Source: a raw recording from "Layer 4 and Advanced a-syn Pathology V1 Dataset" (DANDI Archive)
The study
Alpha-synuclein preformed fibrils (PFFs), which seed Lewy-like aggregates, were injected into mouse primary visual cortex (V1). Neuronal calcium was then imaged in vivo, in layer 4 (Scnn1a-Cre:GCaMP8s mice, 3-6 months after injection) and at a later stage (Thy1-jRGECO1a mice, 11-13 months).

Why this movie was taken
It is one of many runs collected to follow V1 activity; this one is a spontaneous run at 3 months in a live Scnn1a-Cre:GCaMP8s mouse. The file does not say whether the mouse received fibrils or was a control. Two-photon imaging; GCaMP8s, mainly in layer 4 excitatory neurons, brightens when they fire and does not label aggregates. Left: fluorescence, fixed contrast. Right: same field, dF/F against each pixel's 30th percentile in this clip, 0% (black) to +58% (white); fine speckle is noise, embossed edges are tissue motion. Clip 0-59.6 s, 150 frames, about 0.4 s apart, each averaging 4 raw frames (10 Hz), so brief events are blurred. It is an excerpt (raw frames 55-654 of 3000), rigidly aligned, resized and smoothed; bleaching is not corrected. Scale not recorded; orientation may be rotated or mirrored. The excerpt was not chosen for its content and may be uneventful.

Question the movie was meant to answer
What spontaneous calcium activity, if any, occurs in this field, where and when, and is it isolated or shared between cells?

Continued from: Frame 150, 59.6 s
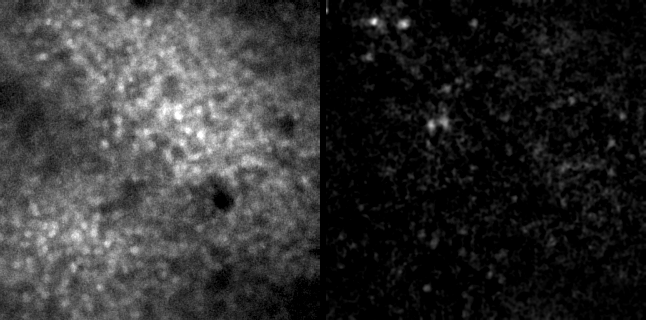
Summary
Layer 4 excitatory neurons receive thalamic input and excite one another, while local inhibition normally limits how many fire. Calcium entering with each spike brightens GCaMP8s, so a soma rising above its own baseline has probably fired. Here, with no stimulus, firing passed among a small, changing subset of neurons. At 0 s a few separated cells stood out. Several scattered cells brightened together at 10.4-10.8 s, then fell out of step, leaving mainly one below the vessel at 11.6 s. An upper-left group emerged around 21.2 s, a lower-left pair was bright by 22.4 s, and upper cells took over from 25.2 s. A central cell dominated at 35.2-36.4 s, lower-field cells at 45.2-48.4 s, and upper-left and left-of-centre pairs at 59.6 s. Many signals lasted seconds, suggesting repeated spiking. Neuropil swung abruptly, often by about 10% in one 0.4 s frame, with deeper lows later. Its peaks still regained nearly the early level at 54.8 s, so bleaching explains little.

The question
The movie answers this partly. Spontaneous activity occurs in scattered neurons throughout the clip and is mostly isolated or staggered: different cells are bright at 11.6, 22.4, 46.4 and 59.6 s. Small groups overlap at 10.4-10.8, 21.2-22.4, 25.2 and 46.8 s, and as neighbouring pairs at 59.6 s, but no burst recruits most visible cells. The best hints of shared drive are at 25.2 s, when two upper neurons start in the same frame as a field-wide neuropil rise, and at 45.2 s, when two lower-field neurons strengthen with another. The shared swings are probably mostly neuropil calcium: resting somata keep their pattern across them and change less than the average. In other mouse V1 recordings, in layer 2/3, neuropil activity is likewise far more coherent over distance than cell firing [PMC5519560]. Movement does coincide with some swings, near 9.6-11.2, 21.6 and 36 s, and no independent marker settles the cause. Averaging to 0.4 s hides spike order, one minute is too short to establish coupling, and no effect of fibrils can be inferred.

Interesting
1. Some neurons stay bright for seconds, such as the lower-field cell from 45.2 to 48.4 s. This could reflect sustained firing, or slow calcium clearance in unhealthy or strongly expressing cells. The persistence is clear, its cause is not. Cell-attached recording during imaging would separate these.

2. Neighbouring neurons often overlap but start at different times, as in the lower-left pair at 22.0-22.4 s. They may share input or excite one another, or meet by chance. Confidence is low. Correlation against distance over all 3000 frames, compared with time-shuffled traces, would test clustering; single-cell photostimulation would test connection.

3. Somata stay bright while neuropil collapses, notably at 22.4 and 55.6 s. Local firing may be partly independent of the pooled input; the unchanged pattern of resting somata makes a large depth change unlikely. Confidence is moderate for both the dissociation and the calcium reading. A calcium-insensitive red reference, with pupil and running recordings, would help.

